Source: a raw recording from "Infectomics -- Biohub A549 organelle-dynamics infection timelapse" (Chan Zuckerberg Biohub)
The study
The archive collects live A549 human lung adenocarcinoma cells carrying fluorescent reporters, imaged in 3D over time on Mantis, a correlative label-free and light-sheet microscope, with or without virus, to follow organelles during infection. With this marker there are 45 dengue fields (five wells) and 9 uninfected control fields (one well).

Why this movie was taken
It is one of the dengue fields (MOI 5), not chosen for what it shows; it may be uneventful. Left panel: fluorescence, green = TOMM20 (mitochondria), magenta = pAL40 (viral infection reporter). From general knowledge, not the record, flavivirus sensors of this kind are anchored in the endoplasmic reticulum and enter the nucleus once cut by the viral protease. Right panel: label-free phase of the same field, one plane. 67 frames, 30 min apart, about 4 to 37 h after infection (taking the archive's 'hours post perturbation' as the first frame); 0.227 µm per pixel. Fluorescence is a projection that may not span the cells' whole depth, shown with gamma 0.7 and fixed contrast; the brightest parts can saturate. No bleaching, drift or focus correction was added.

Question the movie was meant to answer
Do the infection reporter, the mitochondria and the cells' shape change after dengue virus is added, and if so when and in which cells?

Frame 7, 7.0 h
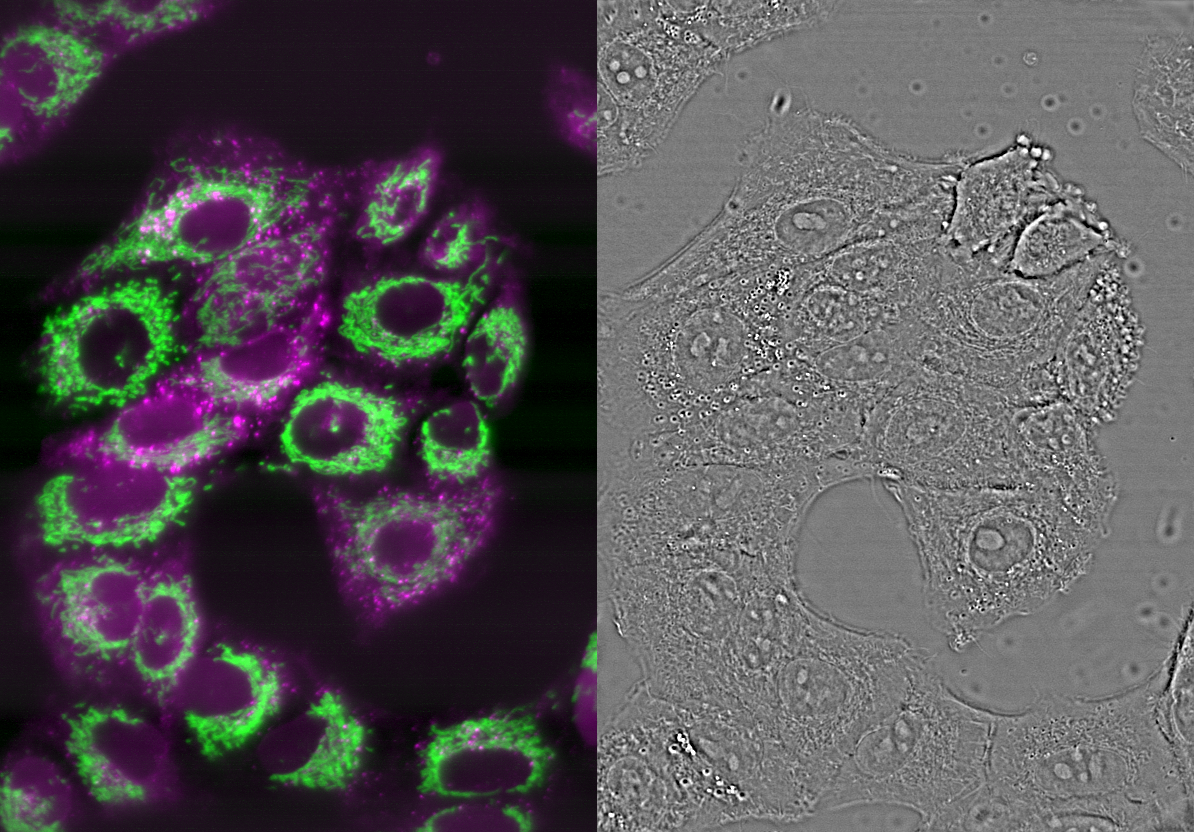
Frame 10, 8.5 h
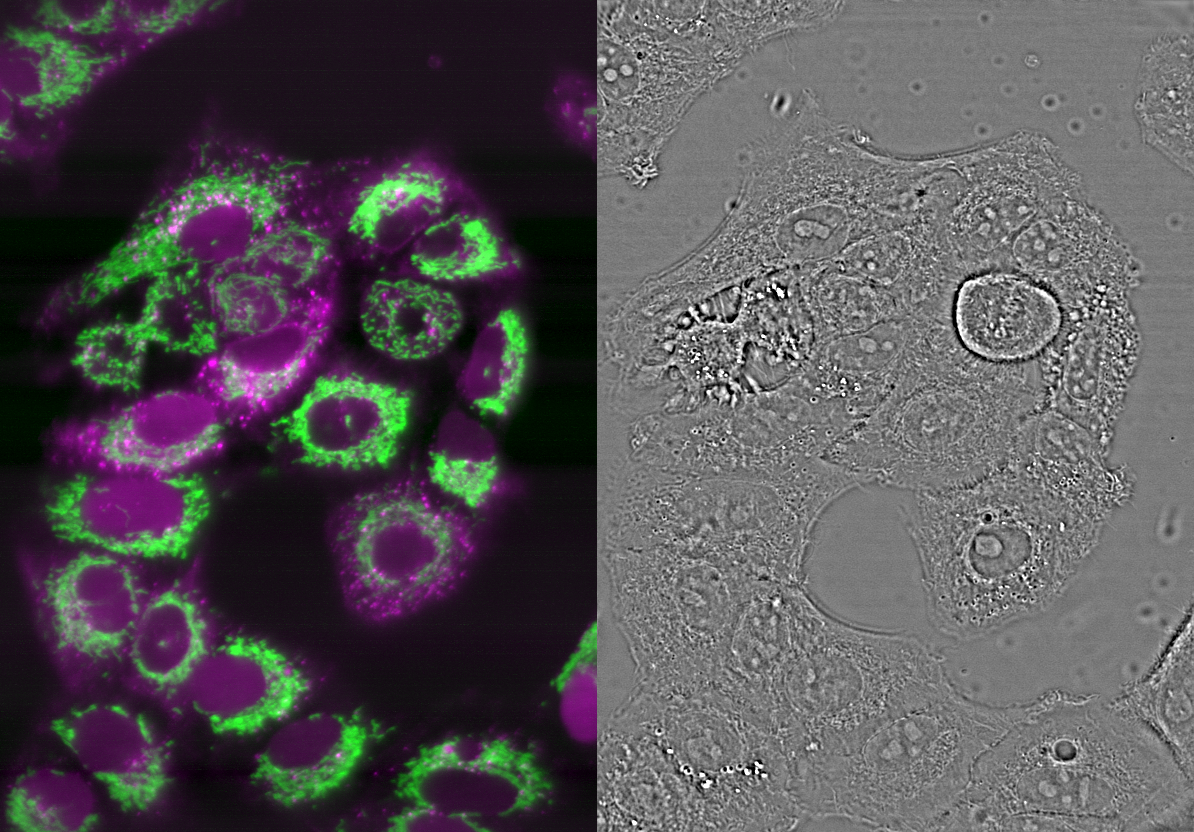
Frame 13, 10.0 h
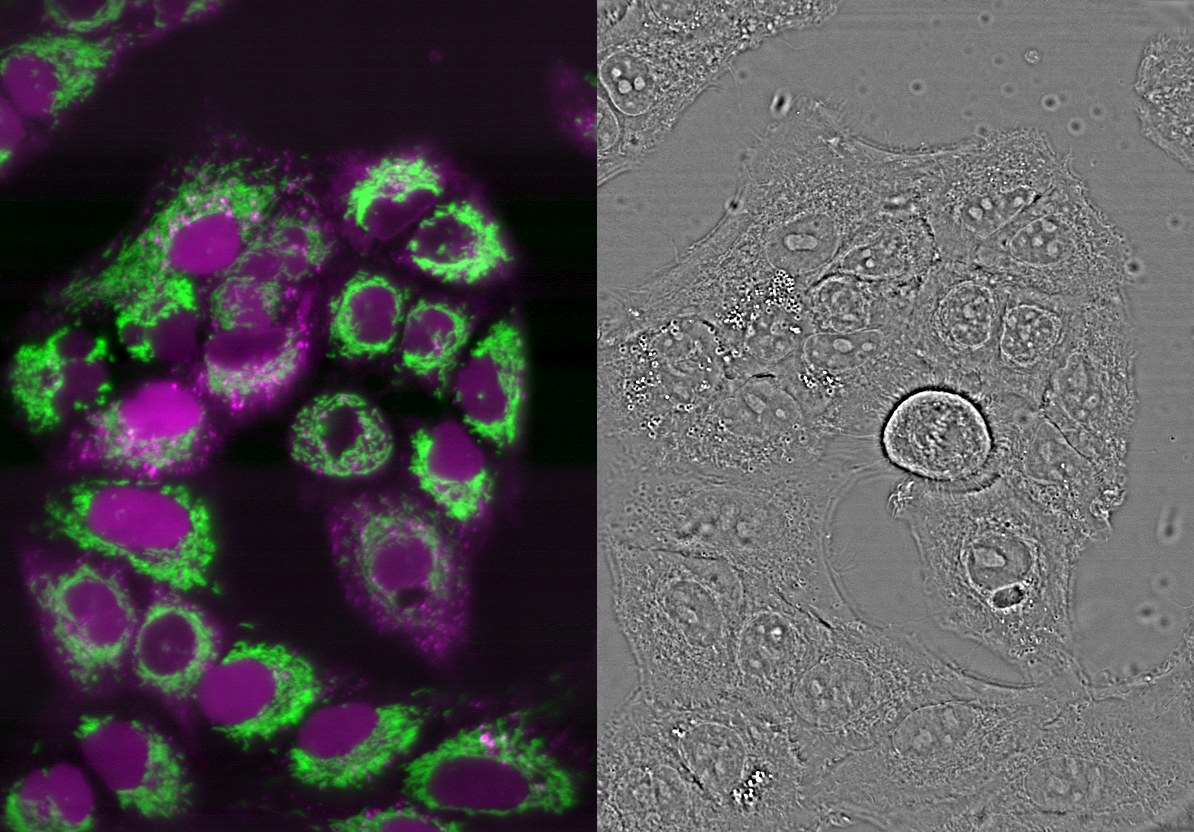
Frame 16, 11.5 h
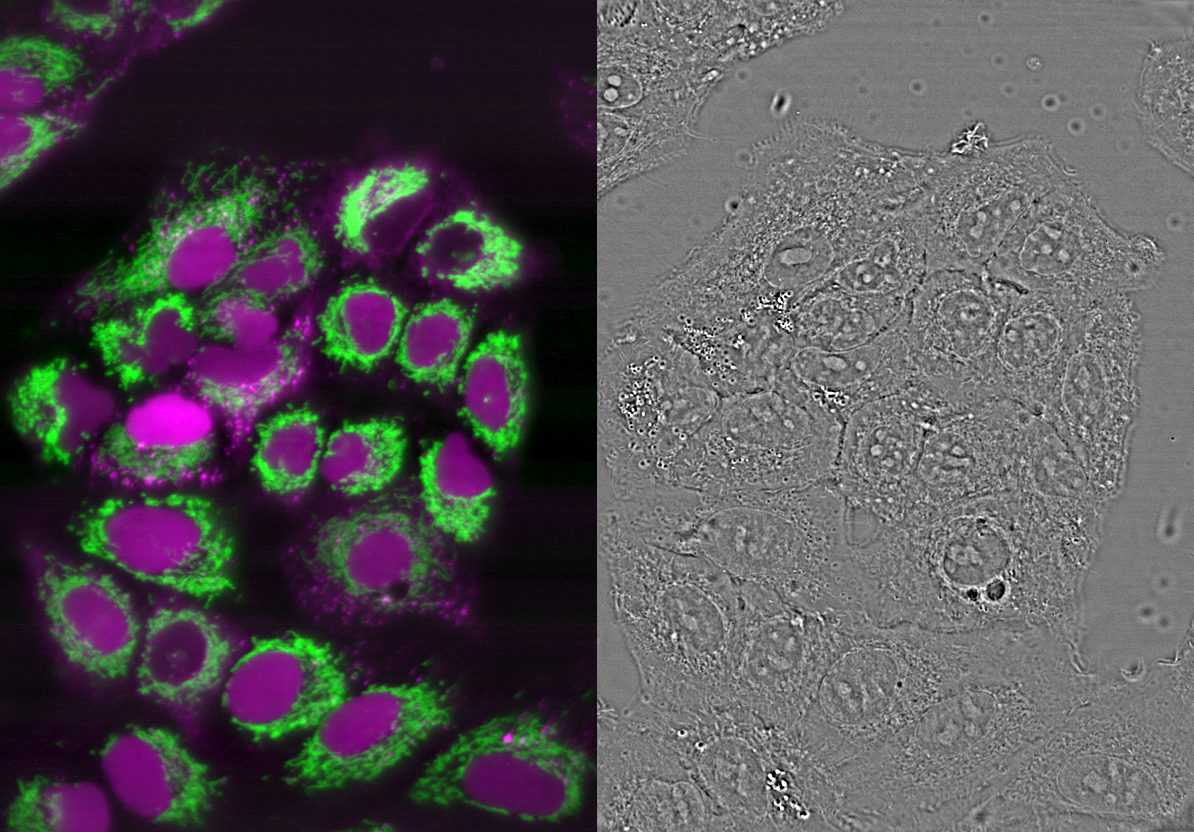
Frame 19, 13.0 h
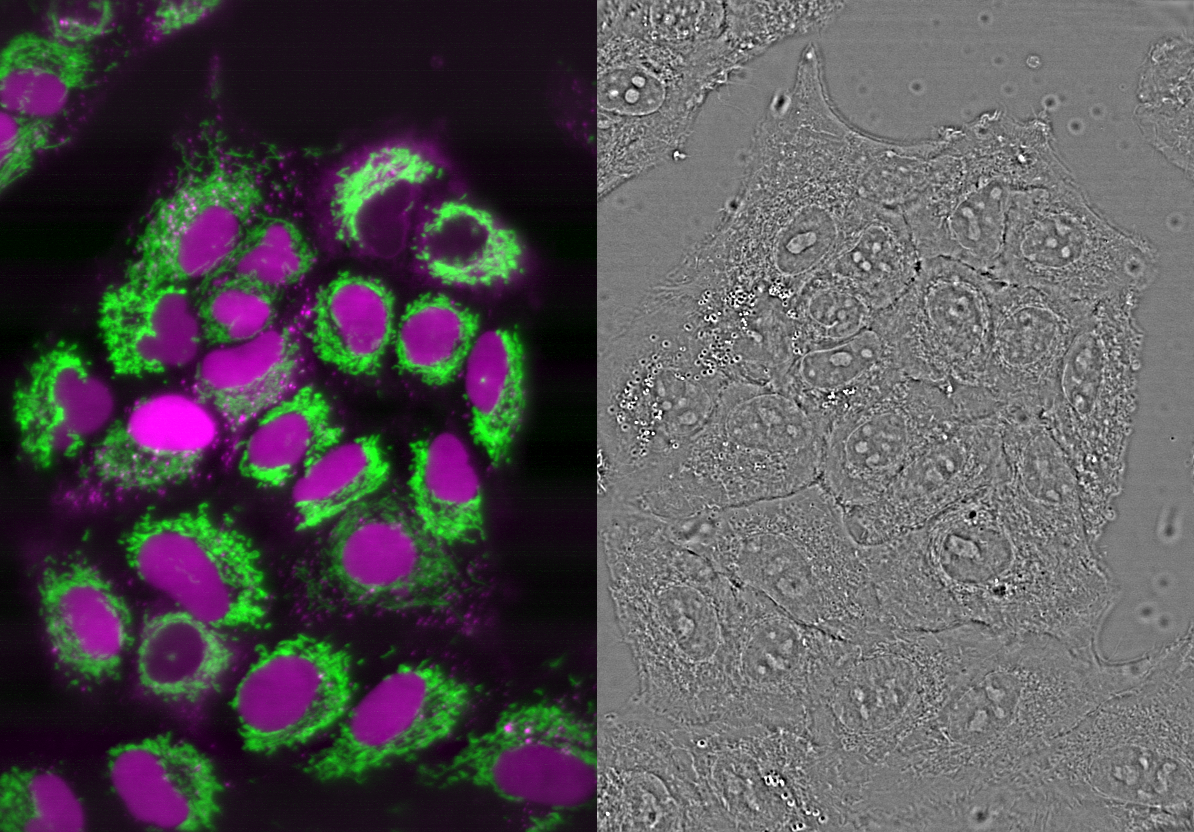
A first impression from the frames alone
A lineage keeps pAL40 out of its nuclei through division while all its neighbours convert. Frames: both upper daughters keep dark nuclei and a cytoplasmic pAL40 haze while cells a few micrometres away fill their nuclei; after the left one divides at 35.5 h its daughters are dim too. The haze shows that sensor is present, and passage through mitosis did not load it into nuclei. Inference: a related family escaped infection, or inherited a restrictive state such as low receptor or entry-factor level or antiviral signalling. At MOI 5 a random miss of every virion would be rare if infectivity were as nominal, although MOI depends on the cell line used for titration. The lineage remains dim for over 20 h beside dying cells.

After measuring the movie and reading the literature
Unconverted cells give unconverted daughters in dengue-treated wells
In three of five dengue-treated fields, all seven filmed divisions of cells that had not switched on an infection sensor gave daughters that also stayed off, which is most simply explained by mother cells that were not productively infected, though infection itself was never tested.

First, what is missing: nothing here tests whether the dim cells are infected. There is no stain for viral protein or RNA, no interferon readout, and no sister pair whose birth before virus addition was filmed. The cause is therefore untested.

What is seen is solid for the main family. The cell at the island's upper edge divides at about 7 h, and both daughters keep dark nuclei inside a faint haze of sensor. The left one divides near 35.5 h and its daughters are dark too. Nuclear signal in the two daughters stays at 0.06-0.13, while a daughter of the adjacent cell climbs from 0.14 to 0.63 in four hours. At the end three dim nuclei (0.059-0.095) lie below all 19 converted ones (0.229-1.0), within the range of uninfected nuclei (0.024-0.095). The first reader's second example fails: the top-edge cell is visible well outside the stated times and is not linked to the family by any division.

Dim cells occur in three of four other dengue fields. In main, B3 and B4, seven of seven filmed divisions of dim cells, from six founders, gave two dim daughters. Of 18 dim cells at 37 h in five fields, 13 come from these families, four at field edges were not traced, and one, in A4, has an apparent sister that converted. Separation is less clean elsewhere: some dim nuclei in B3 and B4 exceed the control maximum, and B3 classes overlap.

The seven of seven does not show inheritance of resistance. An uninfected mother has uninfected daughters, and cells that convert after a filmed division also did so in pairs. The A4 pair leans against an inherited block, though its birth was before filming. The adjacent B4 founders lean the other way.

Escape need not be rare at nominal MOI 5. The nearest paper opened, PMC4697809, infers about 40% uninfected A549 cells at nominal MOI 10. PMC11542551 shows that susceptibility can be remembered in A549 clones, for adenovirus. What remains new is small: filmed families with a protease sensor.

Projection could shift faint values slightly, but not create a several-fold gap between neighbours in the same frames for 30 h.

I favour an uninfected founder with little re-infection (60%), over inherited low susceptibility (15%), interferon protection (13%), sensor failure (10%) and artefact (2%). These are judgements from five of 45 dengue fields, classified by eye. Sisters traced from before inoculation, with NS3 or dsRNA endpoints, would decide.

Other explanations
1. Pre-existing heritable low susceptibility: about 15%. For: three adjacent dim founders in B4; persistence to 37 h; clonal memory of adenovirus susceptibility in A549. Against: 7 of 7 concordance is equally expected from missed mothers; the only apparent sister pair already present at frame 1 with a dim member (A4) is discordant, one converting about frames 18-20 and one dark to 37 h, but its birth was not filmed, so parentage is inferred.
2. Interferon-type protection: about 13%. For: interferon protects A549 from dengue, variably between cells. Against: no readout here; a cell touching the B4 dim cluster converts strongly, as do cells beside the main pair.
3. Infected cells whose sensor fails or responds very weakly: about 10%. For: it could be clonal; no independent infection marker; some dim nuclei exceed control; one dim B3 cell dies about frame 35. Against: haze persists and the cells divide.
4. Focus, projection, bleaching or display artefact: about 2%.
Could projection, averaging or excerpting have produced it? Projection may miss part of a nucleus or add overlying haze, which can shift dim values by a little; it does not explain a many-fold difference from neighbours in the same frames over 30 h. Gamma was inverted before measuring; the brightest nuclei saturate, which only understates the gap. Bleaching lowers late values, yet converted neighbours remain bright. Viewed frames were often 2-4 apart in other fields, so identities there are partly inferred.

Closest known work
NEAREST: PMC4697809 (opened, passages). Same: dengue in A549, live single-cell imaging, cells that stay uninfected (about 40% inferred at nominal MOI 10 TCID50), some neither infected nor interferon-responsive. Differs: no tracing of unconverted mothers to daughters in the passages read. Left as new: only the filmed families, 7 of 7 divisions, with a protease sensor.
PMC11542551 (opened, passages). Same: A549, inherited susceptibility, memory of at least 9 weeks. Differs: adenovirus, clonal populations, not filmed sisters.
PMC9640912 (opened, passages). Same: ER-anchored protease sensor entering nuclei, from about 8 h after dengue infection. Differs: U2OS, no lineage analysis in the passages read.
PMC6299096 (not opened, search abstract). Same: correlated sister fates. Differs: cisplatin, not infection.

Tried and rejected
Complete sensor loss: rejected, haze persists.
Top-edge cell as kin: no supporting division.
B3 sisters from the frame 3-5 division first looked discordant; tracking shows both convert, the lower one later.
Pooled independence calculation (18 dim of 111): discarded, since daughters are not independent.
Frame-1 haze as predictor: founder ring 0.184 against 0.121-0.171 in three converting cells; one founder, not interpretable. It does not suggest low sensor level.
Not done: census of all divisions (so discordant families whose members died or left view could be missed), all 45 fields, automated segmentation, matched controls at earlier frames.

